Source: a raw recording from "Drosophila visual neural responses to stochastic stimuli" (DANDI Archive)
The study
The authors image neurons of the motion-detection circuit in the optic lobe of living fruit flies during visual stimulation, and change ion channel expression in single cell types to ask how the timing of inputs to the direction-selective T4 and T5 cells affects speed tuning.

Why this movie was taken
It is one of many recordings collected to measure the visual responses of individual cell types, and was not chosen for what it shows. This is a female control fly with no manipulation listed. Tm3 neurons, excitatory medulla inputs to T4 (light edges), carry GCaMP6f, which brightens as calcium rises. One grey panel shows two-photon fluorescence (930 nm excitation). The clip is an excerpt (raw frames 4109-4888 of 10105), four raw frames averaged per movie frame, about 0.31 s apart, 0 to 59.69 s. Times assume 13 Hz; the series header says 3 Hz, taken to be an error. Smoothing is 1 px, contrast is fixed, and the scale is not recorded. Stored frames appear already motion-corrected, so jumps or black margins may remain; bleaching is uncorrected. What was shown, and when, is not stored. Horizontal stripes or uniform flicker are probably stray stimulus light. Orientation may be rotated or mirrored, and no structures are labelled.

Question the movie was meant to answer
Does the fluorescence of Tm3 neurons change over time during a visual stimulus session, and if so where and how fast?

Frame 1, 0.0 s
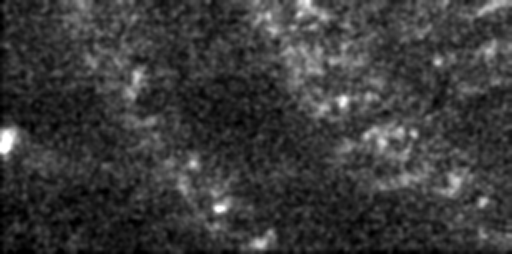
Tm3 neurons carry light-increment signals through the fly's medulla. From other work, photoreceptors drive lamina L1 cells, and glutamate from L1, acting through chloride channels together with a GABA pathway, turns the sign round so that Tm3 depolarises when its patch of the visual field brightens (PMC6845231). Each Tm3 pools a few neighbouring columns through dendrites in outer medulla layers M1 and M5, then sends its axon to layers 9-10, where it releases acetylcholine onto T4 dendrites, and on to the lobula. T4 compares inputs with different delays and filtering, so how fast Tm3 rises and decays helps set which speeds T4 prefers. In this control fly, GCaMP6f reports calcium entering Tm3 neurites, a slowed proxy for voltage; the recording asks when and where it changes during stimulation.

At this moment Tm3 neurites show uneven calcium signal in two oblique, patchy bands separated by a dark zone. In another recording from this fly, a row of cell bodies lies beside a thin band, neurites cross a gap to a denser band, and axons run on beyond it. By that pattern the sparser band is probably M1 and the denser one M5, so both are input arbors rather than terminals onto T4, and the intense spot beyond the sparser band is probably part of a cell body. Small bright knots resemble varicosities, but one frame cannot separate active calcium from dense processes or strong GCaMP expression. This serves as a reference, not a proven resting state.

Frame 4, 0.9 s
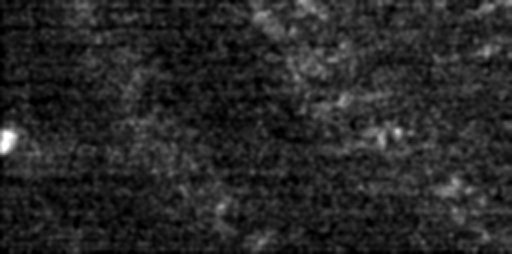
Tm3 neurites in both bands appear to be losing calcium signal over about a second, as if leaving a more depolarised state. The decline is stepwise and broad. The knots in the left-hand, sparser band fade most, with its brightest one nearly gone by 0.9 s, while a compact cluster in the denser band dims but keeps a few bright points. If this is calcium, Tm3 input has probably weakened across many columns at once, as after dimming of a large part of the visual field, and pumps and exchangers are clearing calcium while GCaMP6f unbinds it. A decay of several hundred milliseconds fits this indicator.

The dark zone between the bands also darkens and faint horizontal stripes appear, so less stray stimulus light could explain part of the drop; a small brain movement out of focus could too. The intense edge spot stays bright, but it may be saturated and so is a poor control.

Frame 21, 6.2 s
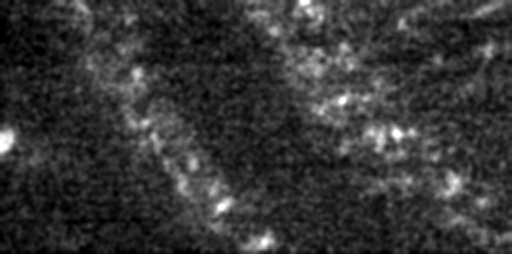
Tm3 neurites stay at low calcium for about four seconds, then refill within about 0.6 s. From 1.8 to 5.5 s both bands hold only faint signal, and knots come and go at noise level. At 5.8 s the sparser band is already about halfway up while the denser band has barely moved; by 6.2 s beaded varicosities light up along the whole sparser band and the denser band has caught up. The gain stays concentrated in the two bands, which argues against stray light. Knots reappear where they were before, so the earlier dimming was not bleaching, though a shift in focus is still possible.

Near-simultaneous recovery across many columns suggests a widespread light increase: L1 would release less glutamate, Tm3 would depolarise, and voltage-gated channels would admit calcium. If the sparser band is M1, the outer arbor may lead here. The stripes persist through the low phase and vanish with the rise. Background light is nearly constant from frame to frame while they are present, and uneven haze first crosses the field at 5.8 s. Tm3 was therefore probably quiet under a steady display, and the rise marks the start of a changing stimulus.

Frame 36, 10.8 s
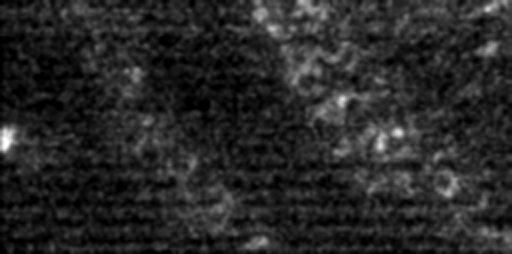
Tm3 neurites lose calcium again, but more slowly than before and unequally in the two bands. The sparser band dims from 6.5 s, keeps a few distinct varicosities at 7.7 s, and is mostly diffuse and faint by 8.6-9.2 s, though still above its level in the earlier quiet phase. In the denser band the main clusters dim less and stay recognisable through 10.8 s, with roughly two thirds of the peak gain kept.

A decline over two to three seconds outlasts GCaMP6f's own decay, so Tm3 calcium was probably falling gradually, through adaptation to the ongoing stimulus or a weakening drive. In other work Tm3 responds transiently to light flashes (PMC6845231). If both bands belong to the same cells, one arbor layer may admit or clear calcium differently. Denser processes or a small focus shift could also contribute to the contrast.

Pronounced fine stripes are back at 10.8 s, after most of the sparser band's fading, so their onset cannot have started that decline. Neither band has yet reached the earlier quiet level, however, so the stripes may still mark the epoch in which Tm3 falls silent.

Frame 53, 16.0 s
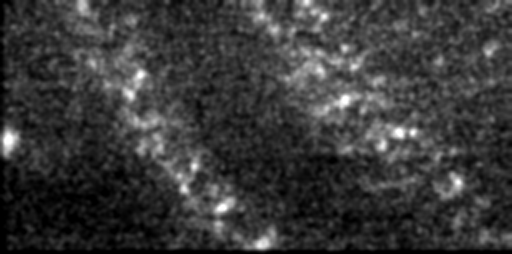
Tm3 neurites go through a second quiet phase and then refill with calcium together. Right after the stripes return the denser band also loses most of its signal, by 11.7 s, and both bands stay faint through 15.7 s. By 16.0 s, a single 0.3 s step later, beaded varicosities shine along both bands, many at the sites that lit at 6.2 s. The same arbors are probably being depolarised again by a widespread light increase, with L1 releasing less glutamate, and bleaching cannot explain the recovery. Two rises about 10 s apart suggest a repeating stimulus, though two are too few to establish a period.

The denser band's late fall indicates that its persistence at 10.8 s was not simply high resting fluorescence; its calcium entry probably lasted until the display changed, although a focus shift remains possible. The sparser band gains proportionally more, from near background.

Stripes weaken at 14.2 s while Tm3 stays quiet, but they do not disappear until the rise, so they still mark the quiet epoch.

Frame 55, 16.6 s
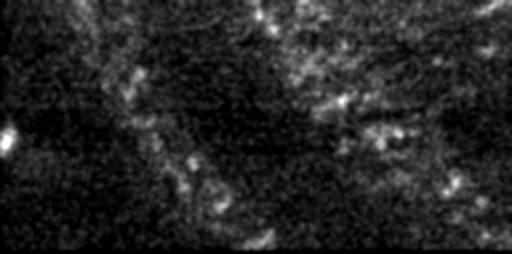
Tm3 neurites hold their raised calcium only briefly, then begin to lose it, again more clearly in the sparser band. Its paired varicosities are still bright at 16.3 s but clearly dimmer by 16.6 s, with their positions unchanged. The denser band keeps its main clusters over the same interval. Probably the excitatory drive has already weakened or adapted, and calcium entry falls sooner in the sparser band's arbors, as in the fall after 6.2 s. A drop within about 0.3 s is near the limit of GCaMP6f's decay, so calcium extrusion alone may not set its speed.

The dark zone between the bands also darkens by 16.6 s, so part of the raw dimming is background light, but the sparser band still loses about a third of its gain relative to the background beside it. A streak strengthens beyond the denser band. Thin neurites run on past that band in another recording from this fly, so the streak is probably a Tm3 neurite filling with calcium slightly later, although a small plane shift could also reveal it.

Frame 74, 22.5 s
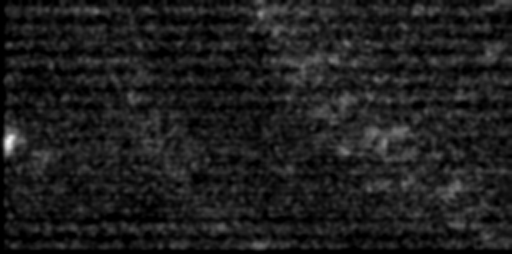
Tm3 neurites complete a second decline in two steps. The sparser band has lost most of its calcium gain by 16.9 s and then fluctuates at a low level, with a partial recovery at 17.8-18.2 s, whereas the denser band keeps its clusters until 20.6 s, then drops within about a second and remains low at 22.5 s. That plateau is too long for GCaMP6f decay, so sustained calcium entry, ended by an abrupt loss of drive, fits. The sparser band mainly shows a transient response to brightening. If both bands belong to the same cells, calcium channels or inhibition may differ between arbor layers.

The denser band starts to fall at 20.9 s, just as the stripes return, about 5 s after the rise and much as at 10.8-11.7 s. At the same moment the sparser band brightens again for about 0.6 s, to roughly 40% of its peak gain, before falling silent. Background light was low just before and then settles to a steady level, so the sparser band probably gives a brief response to that brightening, while the end of the fluctuating stimulus withdraws the denser band's drive. Moving background haze at 17.5-19.7 s looks like stray light from that stimulus, and a focus change at the drop remains possible.

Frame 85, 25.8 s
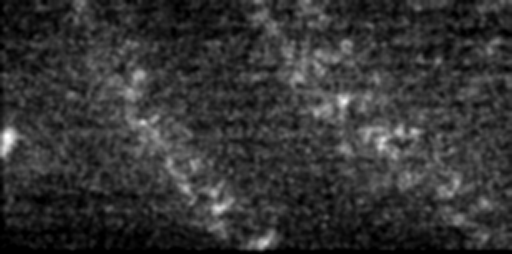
Tm3 neurites refill with calcium for a third time, ending a quiet phase that lasted from about 21.5 to 25.5 s. The sparser band is barely above background at 25.5 s, yet by 25.8 s it is a continuous line of bright varicosities. The denser band, whose clusters never fully vanished, brightens less in proportion so far. Counting from the first frames with raised signal, rises at 5.8, 16.0 and 25.8 s are 10.2 and 9.8 s apart, which now supports a regular stimulus of about 10 s rather than spontaneous activity or chance focus shifts. Each cycle probably holds about 5 s of drive and 5 s without, with a light increase again depolarising Tm3 across many columns.

Stripes wax and wane through the quiet phase, weakest at 23.4 s, without disappearing and without any Tm3 response, so the weaker stripes at 14.2 s are compatible with one display epoch. The dark zone also brightens at 25.8 s, so background light may add to the rise, but it cannot create the beaded pattern.

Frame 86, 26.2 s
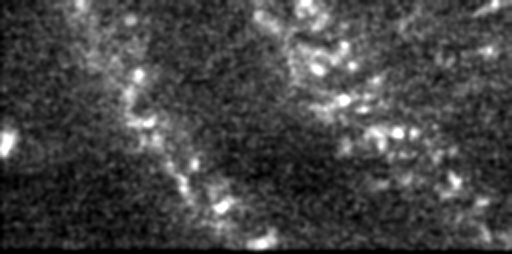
Tm3 neurites in both bands now complete the calcium rise that was only partial at 25.8 s. Within about 0.3 s the denser band's diffuse patches become discrete, very bright varicosities, several of them hardly visible before, and the sparser band's beads strengthen just as much. At 25.8 s the sparser band had covered nearly half of its rise and the denser band about a third, so the denser band is slightly later, as at 5.8 s. Both bands are crossed by the same scan lines, so scan timing cannot produce that order, although the averaged frame straddles the onset. Widespread depolarisation is probably opening calcium channels in both arbor layers; relative to its quiet level, the sparser band gains more.

The stripes fade. Haze brightens the upper part of the dark zone, but lower down the zone darkens while the varicosities beside it brighten strongly, so stray light cannot produce this step. The streak beyond the denser band also appears abruptly, as at 16.6 s. Recurring at a similar phase, it is probably a responding Tm3 neurite, although stimulus-locked movement could sharpen structures too.

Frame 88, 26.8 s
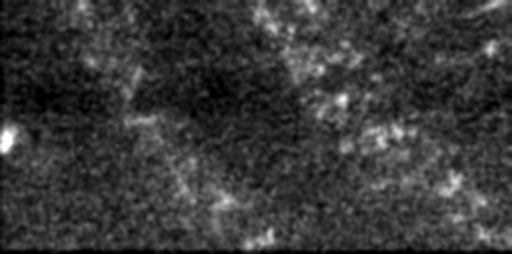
Tm3 neurites pass their calcium peak within about half a second, and the two bands part again. The sparser band's beads dim at 26.5 s, and by 26.8 s the band is a fainter line holding less than half of its peak gain. This fall is about as fast as GCaMP6f can report, so calcium entry there probably dropped steeply soon after the rise without stopping, as expected if those arbors mainly signal the brightening itself. Background around the band's lower half brightens by 26.8 s, so loss of stray light cannot explain the fading there.

The denser band also loses its brightest points by 26.5 s but then changes less, keeping its clusters and about 60% of its gain at 26.8 s. Its response is probably an initial peak followed by sustained entry, rather than purely sustained.

The streak beyond that band dims with the varicosities at 26.5 s but stays visible, as expected of a responding Tm3 neurite, although a small plane shift may alter its apparent length.

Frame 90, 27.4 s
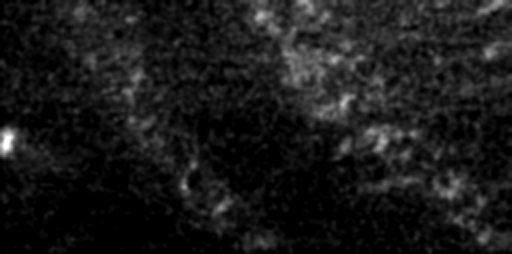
Tm3 neurites keep losing calcium here, more slowly, but most of the visible darkening is a loss of background light. It darkens first across the lower half of the field at 27.1 s, including areas outside both bands, then more widely by 27.4 s, as stray display light would if it changed during the scan.

With that haze gone, the sparser band still holds a few discrete varicosities, two apparently joined by a thin neurite. Relative to the background beside it, the band has slipped to roughly a fifth of its peak gain, so calcium entry has probably dropped to a low level rather than stopped. One knot at the band's lower end fades strongly, though a small brain shift could contribute.

The denser band keeps its main clusters, modestly dimmer and with nearly half of its gain, about 1.6 s after the rise began. That supports sustained calcium entry. The haze recedes with only a small change in either band, so stray light in a single frame is a poor guide to the drive Tm3 receives at that instant, although a delayed response to real dimming cannot yet be excluded.

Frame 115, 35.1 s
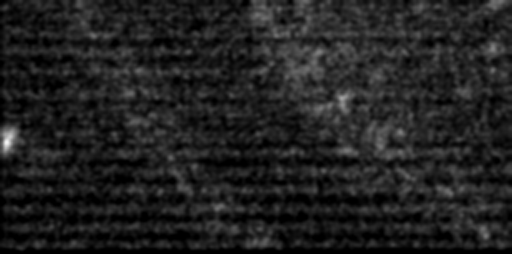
Tm3 neurites complete a third cycle: the denser band sustains its calcium to about 31 s, 5 s after the rise, then drops to its quiet level by 31.4-31.7 s. The stripes return at 30.8 s, just before this drop. The same fall came at 20.9-21.5 s, one 10 s period earlier, so its timing fits a stimulus-locked loss of drive, probably as a fluctuating display gives way to a steady one. Background haze brightens and recedes between 27.4 and 30.5 s while the denser band's clusters persist, making a delayed response to the 27.4 s darkening unlikely.

The sparser band still holds faint beads at 29.8 s, brightens slightly at 31.1 s just after the stripes appear, as at 20.9 s, and reaches its quiet level by 31.7 s. Its response is therefore probably an early peak plus a weak sustained part, with a small second response to the display change. A few denser-band clusters sharpen at 32.6 s, perhaps through focus, but no coordinated refill occurs. At 35.1 s both bands remain low, just before the rise that a 10 s cycle predicts near 36 s.

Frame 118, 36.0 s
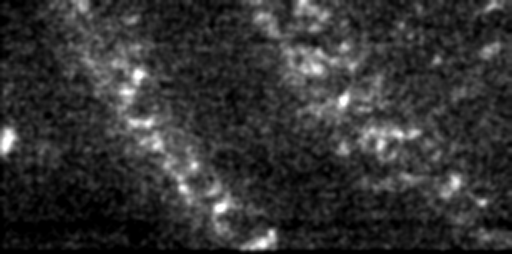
Tm3 neurites refill with calcium for a fourth time, going from quiet to strongly active within a single 0.3 s step. At 35.7 s the sparser band is still at background and the denser band keeps only faint clusters; by 36.0 s beaded varicosities shine along both, while the zone between stays dark. Calcium entry this abrupt and widespread fits fast depolarisation by a light increase, with L1 probably releasing less glutamate onto many Tm3 cells at once. In other work Tm3 is among T4's faster inputs, peaking slightly before Mi1 (PMC5435463), but this sampling gives only an upper limit on rise time.

Counting from the first raised frames, four onsets now average 10.0 s apart, on the predicted schedule. Both bands are already at their peaks together, so the denser band's slightly later rise at 5.8 and 25.8 s is not seen in every cycle, or is too short to resolve here. Stripes weaken sharply with the rise, as before. A small image shift precedes it, but movement alone would hardly light both bands at this phase every cycle.

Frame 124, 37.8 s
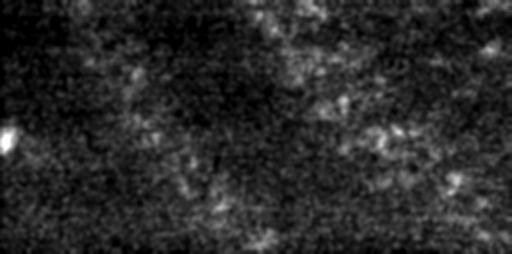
Tm3 neurites again pass from a brief calcium peak to a lower, sustained level, with the larger drop in the sparser band. Its beads dim sharply between 36.0 and 36.3 s, even along its lower part, where background brightens, so loss of stray light cannot explain the fall. The decline then slows, with a small recovery at 37.2 s in both bands; several varicosities persist at the same sites through 37.5 s and are faint but present at 37.8 s. The denser band also loses its brightest points early, yet keeps its main clusters nearly 2 s after onset.

This repeats the third cycle and supports an early peak plus a weak sustained part in the sparser band. After the light increase, Tm3 depolarisation probably relaxes through adaptation or delayed inhibition, cutting calcium entry without ending it. The recovery at 37.2 s follows a brightening of the background, so renewed light increases may be adding small responses on top. Why the bands differ remains unresolved.

Haze spreads over both bands and the dark zone at 37.5 s and clears by 37.8 s, so part of the final raw dimming is background; slight frame shifts may also blur single beads.

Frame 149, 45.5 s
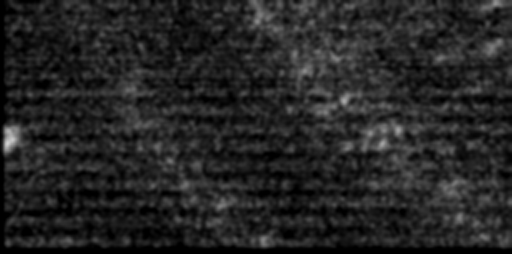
Tm3 neurites finish a fourth cycle: the denser band sustains its calcium for at least 4.3 s after the rise, then loses much of it between 40.3 and 41.8 s as stripes return. Bracketed at 4.3-5.8 s after onset, this fall matches the earlier cycles and fits a stimulus-locked loss of drive, with L1 probably releasing more glutamate again. The sparser band holds only a few faint beads at 39.1-40.3 s and weakens further, again consistent with an early peak and a small sustained part.

From 43.1 to 45.5 s both bands stay low, although the denser band's core clusters remain faintly visible, probably reflecting resting fluorescence or residual calcium. Stripe strength varies without any coordinated Tm3 response. A registration offset appears with the fall and the edge spot dims by 45.5 s, so a plane shift may contribute, but the clusters keep their arrangement. No refill has begun; a 10 s cycle predicts one near 46 s.

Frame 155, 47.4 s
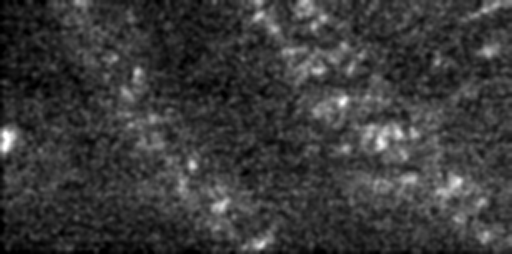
Tm3 neurites refill with calcium for a fifth time, on schedule but more gently than before. At 45.8 s the stripes fade, the sparser band is still low and the denser band is only slightly raised; by 46.2 s beaded varicosities appear along both. Five onsets now average about 10 s apart, firmly supporting a repeating stimulus that drives many Tm3 cells together, probably as L1 releases less glutamate.

The sparser band shows no clear early peak this time. Its beads stay moderate through 46.8 s, look blurred at 47.1 s, and strengthen by 47.4 s, over 1 s after onset. The early peak with a weak sustained part is therefore not a fixed property of those arbors; a weaker or different light step, or partial adaptation, could remove it. The denser band peaks sooner, by 46.5 s, and persists, so the order of the bands at 5.8 and 25.8 s is reversed here. The lead may depend on how the stimulus begins rather than on a fixed delay between layers.

Dark and hazy background zones shift between frames from 46.5 to 47.1 s, probably changing display light, and account for some of the flicker. Beads remain visible within the dark zones, so the response itself is not stray light, although slight focus changes may affect its apparent strength.

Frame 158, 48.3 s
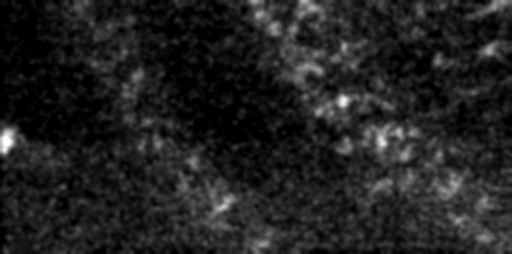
Tm3 neurites in the denser band keep their calcium raised about 2 s after the fifth onset, while the sparser band reaches its own maximum only at 47.7 s and then weakens slightly. The denser band's main clusters hold their places and stand out at 48.3 s even though the background around its upper part has become nearly black, so stray light cannot be producing them. Sustained calcium entry, with Tm3 probably still depolarised by the ongoing stimulus, fits this as in earlier cycles.

The sparser band's gain at 47.7 s extends along its whole length, including the lower end, where the background beside it is darkening, so it is probably real calcium. It comes about 1.5 s after onset, too late to be a response to the initial light step, and follows brighter background at 47.4 s; a renewed light increase within the epoch is a likely cause. By 48.0-48.3 s the band has lost about a quarter of that gain, by adaptation, delayed inhibition or a weaker stimulus, although a small focus shift could contribute.

The haze boundary moves through the field without a matching change in the denser clusters, so it probably reflects display light modulated during scanning.

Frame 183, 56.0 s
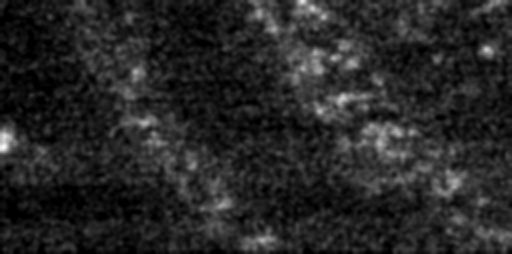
Tm3 neurites complete a fifth cycle and refill with calcium for a sixth time. The denser band keeps its clusters through 51.1 s, about 5 s after onset, then drops within 0.3 s to near its quiet level. Stripes are already visible at 50.8 s, as they were at the same phase at 10.8 s. This order fits the change to a steady display that then withdraws excitation, with Tm3 calcium entry falling. Haze inflates the 50.8 s signal, but the clusters stand out from it.

The sparser band brightens once more at 51.1 s, a beaded line along its length, and falls by 51.4 s. It did the same at 20.9-21.2 s, and again the background had just gone from dark to a steady level, so this is probably a brief response to that brightening. A frame shift at 53.5 s may dim some structures, yet core clusters stay recognisable through 54.8 s.

By 56.0 s beads reappear along both bands and the stripes are gone. At 55.7 s the bands are still close to their quiet level, so the rise falls between these frames, consistent with the 10 s cycle and a repeated light increase. Recovery at the same sites argues that bleaching has not removed much signal. The sparser band is again moderate at this first step.

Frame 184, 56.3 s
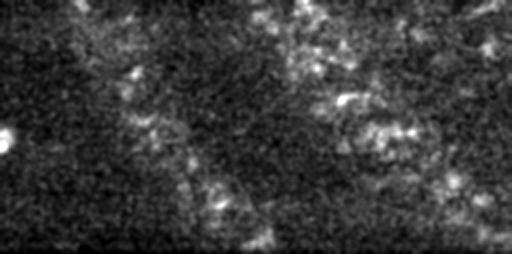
Tm3 neurites in the denser band are still taking up calcium, so the sixth rise was incomplete at 56.0 s. Within about 0.3 s, several varicosities there become much brighter, most clearly the one at the end of a short, elongated neurite and a row in the next cluster. The sparser band gains less: it had already covered about 70% of its rise, the denser band nearer 60%. Depolarisation is probably still driving calcium entry, with GCaMP6f's own rise adding some lag.

Neither band is falling yet, so this is the first peak of the cycle. The denser band's slightly later gain resembles 5.8 s and 25.8-26.2 s, though 36.0 s showed no lag and 45.8-46.5 s the opposite order.

The dark zone brightens clearly, but haze cannot make discrete beads, and both bands also gain relative to the background beside them. The edge spot brightens and the streak beyond the denser band sharpens, while one neighbouring patch fades, so a small focus shift may exaggerate the gain.

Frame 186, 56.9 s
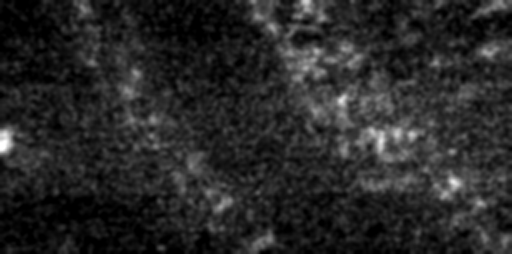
Tm3 neurites pass their sixth calcium peak and settle toward a lower level, in both bands this time. In the sparser band, the upper beads are already dimmer at 56.6 s although the haze around them has not receded, and the middle ones weaken further by 56.9 s while haze lies across that stretch, so loss of stray light cannot explain the fall; the band as a whole keeps about half of its peak gain. In the denser band, the sharpest points in the upper cluster blur by 56.6 s and the short neurite's bright end fades more gradually, whereas the row in the next cluster persists, only moderately dimmer, and about 70% of the band's gain remains. Calcium entry probably drops soon after the light increase, through adaptation, delayed inhibition or a change in the stimulus, without stopping.

The peak at 56.3 s followed by this fall resembles the third and fourth cycles, but it is smaller in the sparser band. The neurite's side arm disappears and cluster outlines change, so a small plane shift probably exaggerates the loss at individual varicosities.

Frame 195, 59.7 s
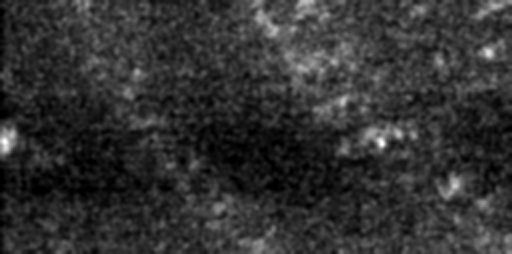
Tm3 neurites show a second calcium rise within the sixth active phase instead of simply settling. Both bands dim further at 57.2 s, then within a single 0.3 s step the sparser band regains a beaded line at 57.8 s, brighter than at this cycle's onset, while the denser band's clusters brighten more modestly. The background recedes in that step, so haze is not the source; it had brightened one frame earlier, at 57.5 s, as stray light from a brighter display would. The sparser band fades by 58.5 s. A renewed light increase probably depolarised many Tm3 cells briefly, so adaptation need not explain all of the fall at 56.9 s. The denser band's plateau may therefore include repeated transients blurred by GCaMP6f. A small image shift at 57.8 s leaves refocusing possible.

Later haze moves through the field while the denser clusters persist to 59.7 s, about 3.7 s after onset, before the expected fall. Over the minute, Tm3 fluorescence rises about every 10 s, usually within 0.3-0.6 s, and falls sooner in the sparser band. Recovery at the same sites, from an unchanged quiet level, argues against appreciable bleaching.

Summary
Tm3 neurons depolarise when their part of the visual field brightens; in other work this needs glutamate-gated chloride channels downstream of L1 and a GABA pathway (PMC6845231), and Tm3 then excites T4 with acetylcholine. Here GCaMP6f in Tm3 neurites alternated between about 5 s of raised and 5 s of low calcium. The clip opened at the end of one active phase, with signal falling by 0.9 s. Coordinated rises then began at about 5.8, 16.0, 25.8, 36.0, 46.2 and 56.0 s, along two beaded bands. Compared with another recording from this fly, the sparser band, beside the cell bodies, is probably layer M1 and the denser one M5, so both are input arbors rather than terminals onto T4. The sparser band usually weakened within 1-2 s, sharply after 26.2 and 36.0 s, to 15-40% of its peak gain. The denser band held 40-70% for about 5 s, then fell just as fine stripes returned, for example at 20.9-21.5 and 30.8-31.4 s. Background light is steady while Tm3 is quiet and changes strongly from frame to frame while it is active, so the cycle is probably a fluctuating stimulus alternating with a steady display; the stimulus itself is not stored.

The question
Yes for change, place and approximate speed. Tm3 fluorescence changes in the varicosities of both bands, about every 10 s. Rises take 0.3-0.6 s in most cycles, as from 35.7 to 36.0 s; falls take about 0.3 s to several seconds. The sparser band fades sooner, as at 26.2-26.8 s, while the denser band's clusters persist at 27.4 s. Varicosities lit again at the same sites, and an unchanged quiet level over six cycles, argue against appreciable bleaching. Without stimulus records the movie cannot show which visual feature drives each change, or Tm3's true latency. Moving haze, as at 59.7 s, small image shifts, indicator lag and frame averaging limit amplitudes and rates. All times depend on the assumed 13 Hz.

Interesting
First, the bands decay differently: the sparser one peaks early, the denser one sustains. In other work Tm3 responds transiently to flashes, and the GABA contribution to its response is strongest in M1 (PMC6845231), so inhibition may differ between layers. However, in a second recording from this fly the two bands followed each other closely. I am sure of the difference here and unsure of its generality and cause. Image single Tm3 cells across layers, alongside voltage imaging and a calcium-insensitive red marker.

Second, Tm3 responds within active phases as well as at their start. Both bands rose again at 57.8 s, just after background light brightened, and the sparser band flashed briefly at 20.9-21.2, 31.1 and 51.1 s as the display became steady. The onset peak was sharp at 36.0 s but absent at 46.2 s. Varying light steps are the simplest explanation; adaptation or behavioural state could add. Confidence is moderate; align calcium to logged luminance and repeat identical steps while tracking walking.

Third, the denser band rose later than the sparser one at 5.8 and 25.8 s, and slightly at 56.0 s, but not at 36.0 s, and it led at 45.8-46.5 s. The same scan lines cross both bands, so scan timing is not the cause; layer-specific calcium entry or the form of the light step may be. Confidence is low; fast line scans through both layers of one cell would decide.

